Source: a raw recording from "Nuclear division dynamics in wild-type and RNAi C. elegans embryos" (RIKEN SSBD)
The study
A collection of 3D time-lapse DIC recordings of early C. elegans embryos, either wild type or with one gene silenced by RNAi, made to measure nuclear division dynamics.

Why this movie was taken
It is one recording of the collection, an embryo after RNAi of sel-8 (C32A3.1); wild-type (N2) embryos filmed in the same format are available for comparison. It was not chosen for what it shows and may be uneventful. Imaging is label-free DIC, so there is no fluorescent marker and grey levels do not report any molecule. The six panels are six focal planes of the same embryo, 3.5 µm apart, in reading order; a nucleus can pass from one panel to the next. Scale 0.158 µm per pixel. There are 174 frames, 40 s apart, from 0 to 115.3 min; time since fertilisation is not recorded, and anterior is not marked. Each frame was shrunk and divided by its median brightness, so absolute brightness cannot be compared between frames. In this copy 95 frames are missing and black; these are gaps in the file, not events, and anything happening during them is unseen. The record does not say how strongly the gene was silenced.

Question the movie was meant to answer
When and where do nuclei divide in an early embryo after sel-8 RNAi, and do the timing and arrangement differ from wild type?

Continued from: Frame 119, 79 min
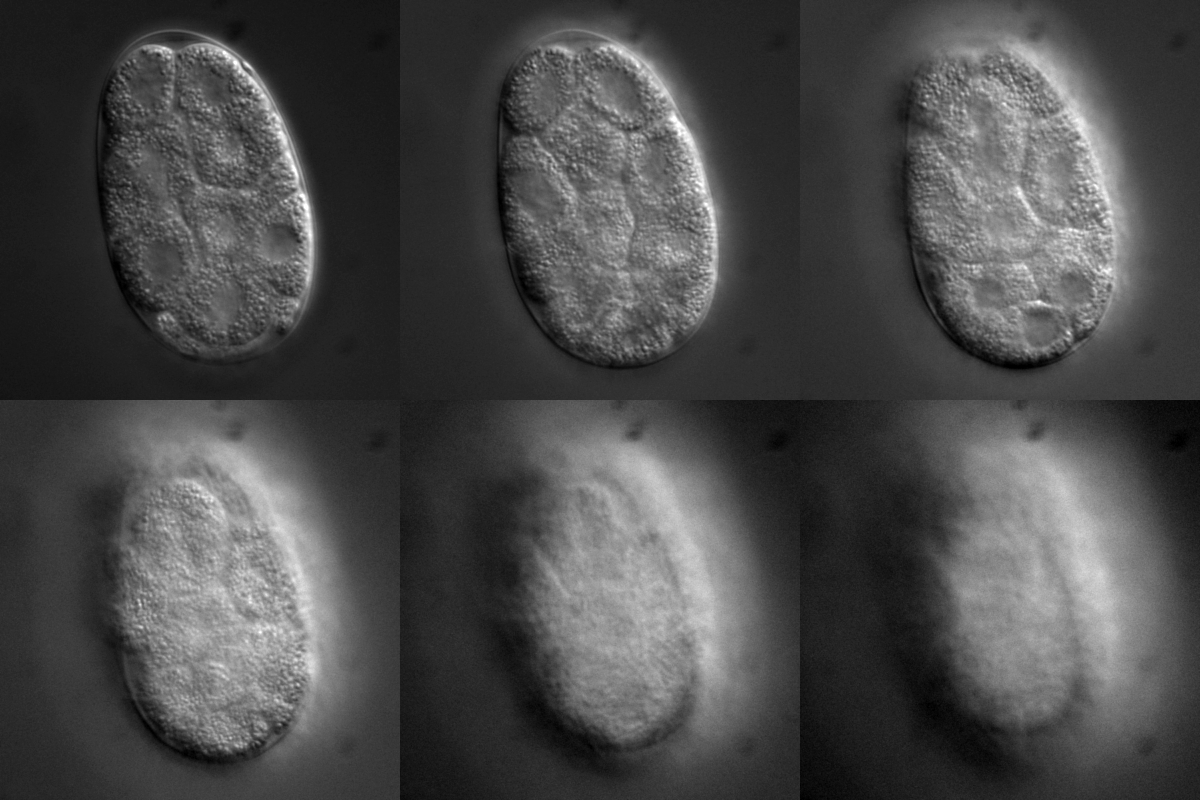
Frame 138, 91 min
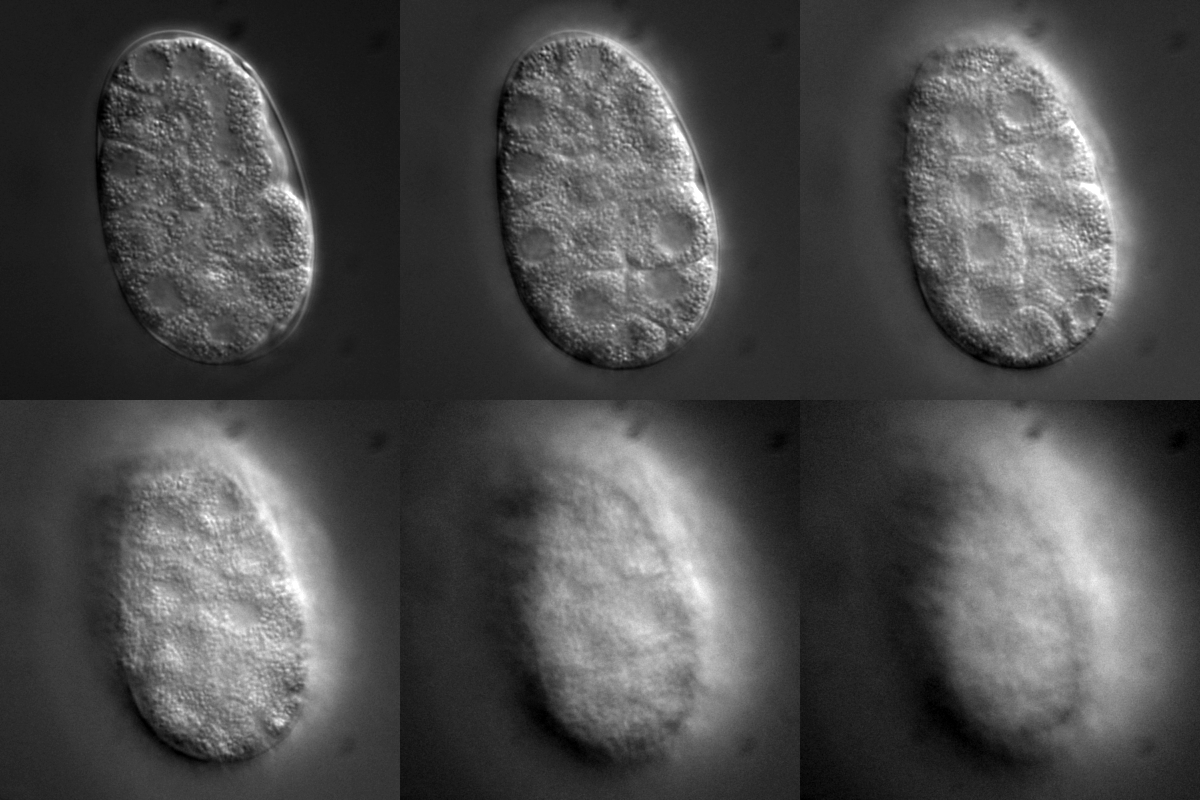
The AB lineage has completed another division round, taking the embryo from about 15 cells to the mid-twenties. At 81 min many AB nuclear zones are small or indistinct and new membranes cross the anterior cells; by 82–83 min more numerous, smaller rounded nuclei occupy the anterior and dorsal cells. Cleavage without growth partitions the same cytoplasm into smaller cells.

P3 has divided too: by 85 min a cleft separates two small cells near the ventral posterior pole, and both show nuclei by about 89 min. They would be P4, nearer E, and D, though their identities are tentative. At the end of the interval MS's anterior daughter follows: its large round nucleus at 89 min becomes a long anterior–posterior clear zone by 91 min, so it is in mitosis.

Two adjacent ventral cells with large, intact nuclei are probably Ea and Ep. The anterior one bulges beside a widened fluid pocket. In wild type, the E daughters gain a gap phase that lengthens their cycle, and move inward from the 26-cell stage as apical actomyosin contracts. Both still reach the ventral surface, so ingression is not evident. The lineage order remains broadly normal.

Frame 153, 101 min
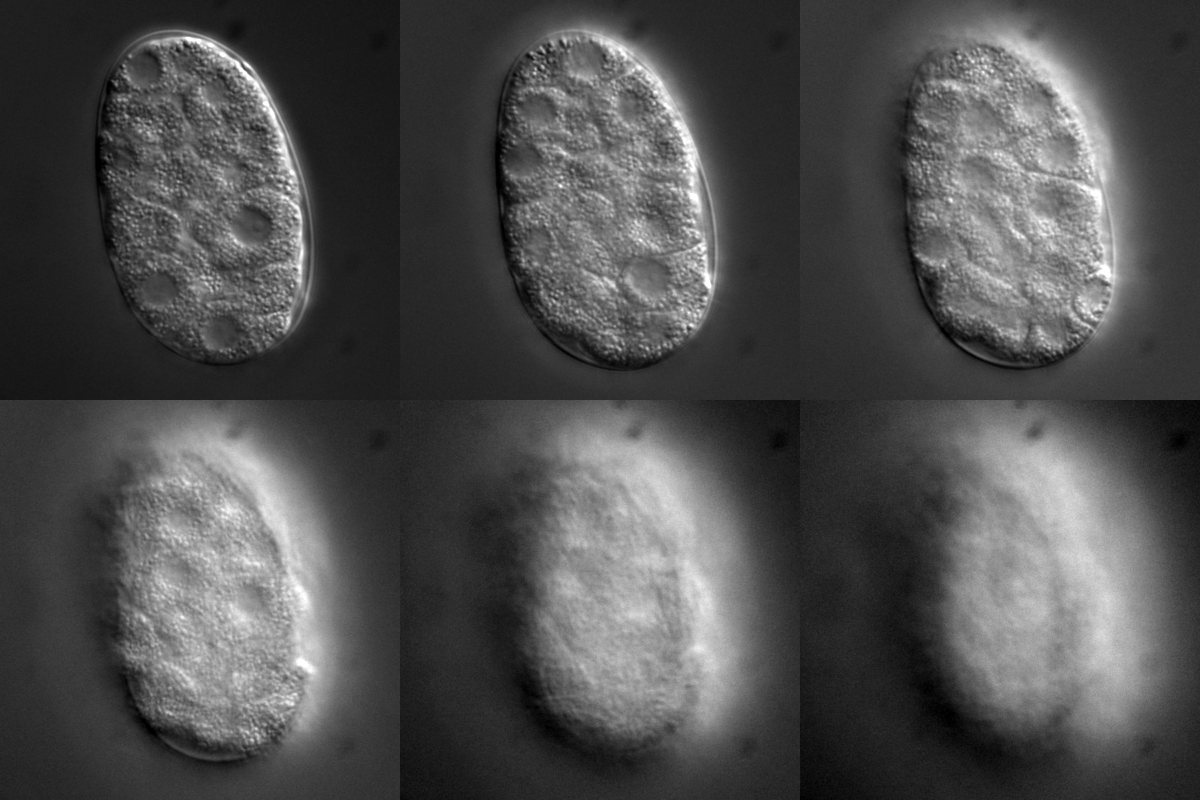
MS's anterior daughter completes its division and the two C daughters follow into mitosis, while Ea and Ep remain in interphase. By 93 min a ventral notch separates the two cells formed from the elongated MSa spindle. In wild type, endoderm internalisation is under way around the birth of these MS granddaughters, which border Ea, while P4 borders Ep (PMC10081768). In the third plane, Ca and Cp still have two broad nuclear zones at 98 min; by 101 min these are oblique, elongated clear zones, consistent with spindles. No C furrow is certain. A fluid gap opens beside them at the posterior pole, perhaps as mitotic rounding pulls the cells off the eggshell.

Ea and Ep keep large, sharply outlined nuclei about 30 min after E divided. This long cycle accompanies endoderm fate in wild type, whereas losing that fate makes E divide on an earlier, MS-like schedule, so it fits successful P2-to-EMS signalling.

Ea's nucleus moves about 3 µm away from the ventral surface, its bulge flattens, and the small probable P4 edges anteriorly toward Ep. Together these suggest that ingression is beginning, though neighbour spreading or slight rolling could contribute and Ea still reaches the surface.

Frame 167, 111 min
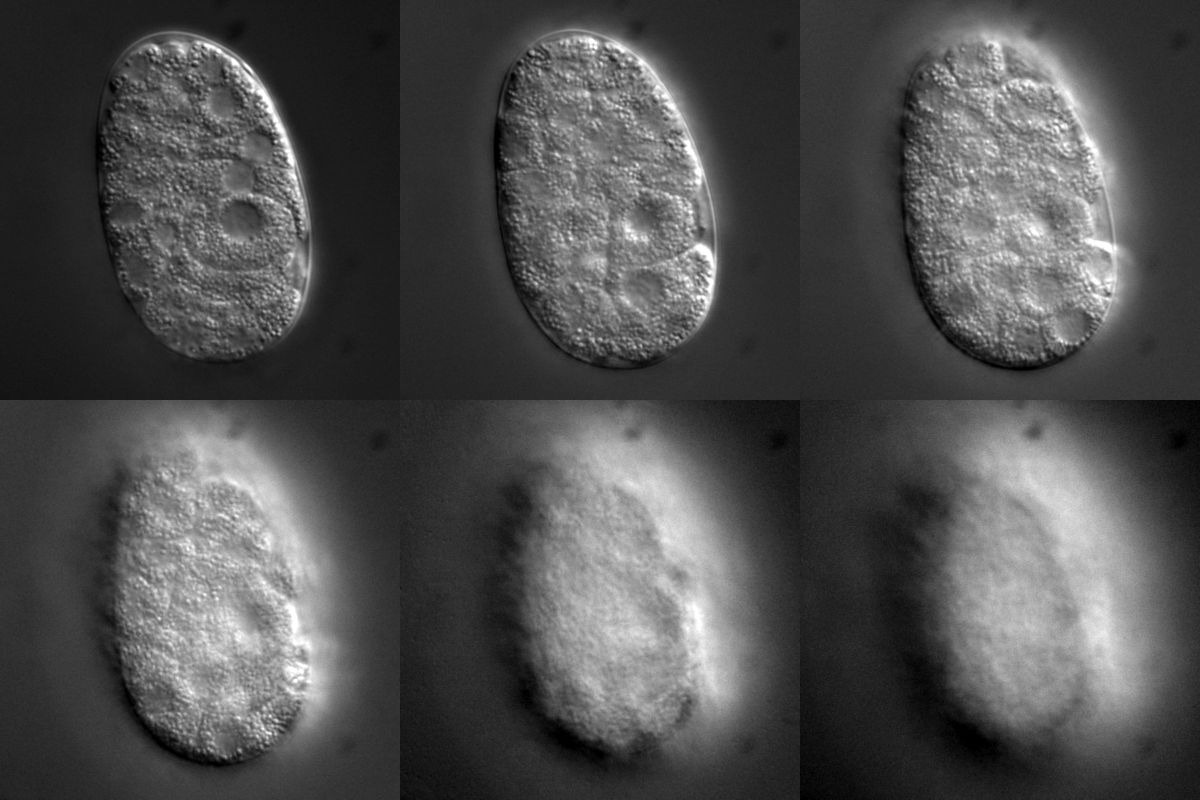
The C pair and then the AB lineage divide, while Ea and Ep keep waiting and begin to be closed over. By 103 min the elongated C spindle zones have been replaced by rounding cells with short bright membranes between them. Visible AB nuclei are still round and intact at 104 min. At 108–109 min many are ragged or gone and the anterior cells round apart, opening clefts between them, as expected in mitosis; by 110–111 min small new nuclei appear in several, probably taking the embryo beyond 40 cells.

Ea and Ep keep large nuclei about 42 min after E divided. Ea's nucleus now lies about 5 µm farther from the eggshell than at 89 min, and a fluid cleft lies over its ventral face. The small probable P4 slides about 4 µm anteriorly along the ventral surface during this interval, ending between Ep and the eggshell in the second and third planes. In wild type, contractile Ea and Ep are sealed over by extensions from their neighbours (PMC3583717), and this arrangement fits that process. Ea's ventral face is not yet covered in these planes. The lineage order reveals no sel-8 effect.

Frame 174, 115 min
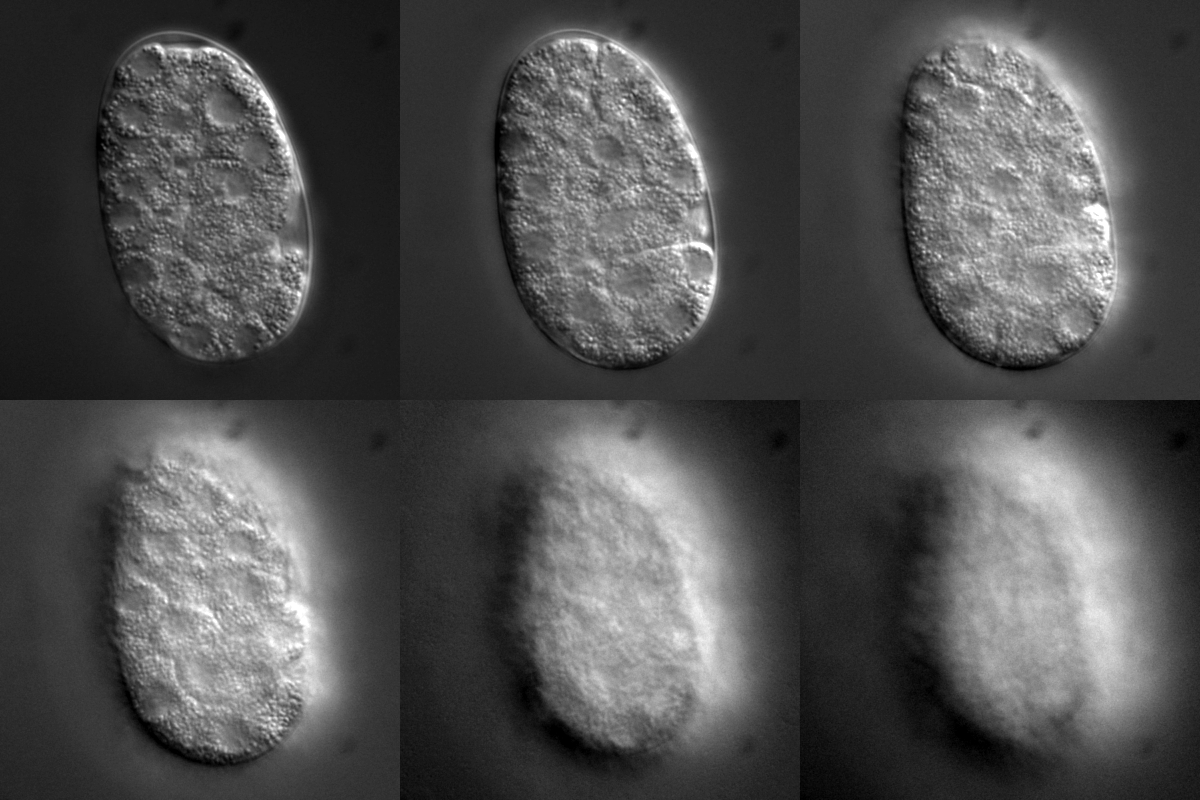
Ea and Ep appear to end their long interphase and enter mitosis, while many AB descendants return to interphase. Ea's large, round nucleus becomes oval by 113–114 min, then a broad, indistinct clear zone by 115 min, consistent with envelope breakdown and spindle assembly. Ep's nuclear outline fades over the same interval. No E furrow is certain. This is about 44–46 min after E furrowed, so the delayed cycle that normally accompanies endoderm fate is kept.

Anteriorly, rounded AB nuclei become distinct again and a longitudinal membrane separates two cells at the tip, as expected after telophase. These cells pull away from the anterior eggshell.

The small, clear cell at the ventral edge, probably P4, has a nucleus and lies between Ep and the eggshell, so Ep is covered at least in these planes. Ea lies deep, its ventral face opening onto a fluid-filled cleft bounded behind by P4 and in front by smaller cells. Ingression is therefore advanced but not visibly complete. In wild type both cells are normally fully covered before they divide (PMC10081768); Ea could still be covered before its furrow, which the movie does not reach.

The movie ends with no clear sel-8 division defect; Notch-dependent fates remain untested.

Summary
The embryo divides maternal cytoplasm without growing, using polarity and cell contacts to give each lineage its own clock. Pronuclei met by 3 min after a transient pseudocleavage furrow, and an off-centre spindle split the zygote from about 10 min into larger AB and smaller P1. AB then divided before P1, giving the four-cell arrangement around 29 min, with ABp touching P2. AB daughters divided between 40 and 43 min, EMS at about 47–49 min and P2 at 51–53 min. The AB cells divided again at about 60 min, MS and E together at about 69 min, C by 76–77 min, the next AB round at about 80 min and P3 by 85 min. MSa divided at about 93 min, the C daughters at 101–103 min and the AB cells again at 108–110 min, whereas the E daughters waited until about 113–115 min. From about 95 min the E cells moved inward while probable P4 slid over Ep, the start of gastrulation. Mitotic rounding and changing tension probably drove much of the other repacking. In wild type, SEL-8 helps Notch-receiving nuclei change transcription; DIC cannot show that step.

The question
The movie answers this partly. It shows when and where many nuclei divide, best through the eight-cell stage: AB, P1, then AB daughters, EMS and P2, followed by slower MS, E and C and the late E pair. Early order, four-cell geometry and spindle placement match three wild-type embryos in the same format. The pace does not: from first furrow to the third AB round took about 50 min (49–53) here against 41–43 min in those embryos, and the first-furrow-to-AB and AB-to-third-round intervals were both longer too. A roughly proportional slowing of about a fifth is what a stage some 1.5–2 °C cooler would give at the Q10 of 2.8 reported for early embryonic cycles (PMC12394406), and the file names suggest different sessions, so I cannot assign it to sel-8. Later division times were not measured in wild type, later identities are tentative, one embryo was examined and knockdown strength is unknown. A normal order therefore does not show that SEL-8 is dispensable.

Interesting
1. Ea's ventral face still opened onto a fluid cleft at 115 min, when both E nuclei had probably broken down, although P4 had moved about 8 µm forward and covered Ep in the visible planes. In wild type both cells are normally covered before dividing (PMC10081768). Ingression was clearly in progress; whether it was late is uncertain, because the E furrows were not reached and the whole surface was not seen. Confidence in movement is moderate, in delay low. Test: film membrane and myosin-II markers with an endoderm reporter in control and sel-8 RNAi embryos at one controlled temperature.

2. Between 35 and 37 min, before mitosis was visible, EMS pushed about 5 µm anteriorly along ABa while P2 spread under ABp and closed the cleft. Cell-cycle-linked cortical stiffening in the AB cells may drive this. I am confident of the shape change, not its cause. Test: image cortical myosin and measure tension by laser cutting, with AB mitotic entry delayed.

3. AB mitotic entries spread out: about 22–24, 39, 56–58, 78 and 104–108 min. Such lengthening occurs in wild type, through longer interphases that track shrinking cell size (PMC4309120); altered balance of maternal regulators is another possibility. Confidence is moderate for the trend, low for the mechanism. Test: trace histone-labelled nuclei in both genotypes and vary cell size, CDC-25 or PLK-1 dose.

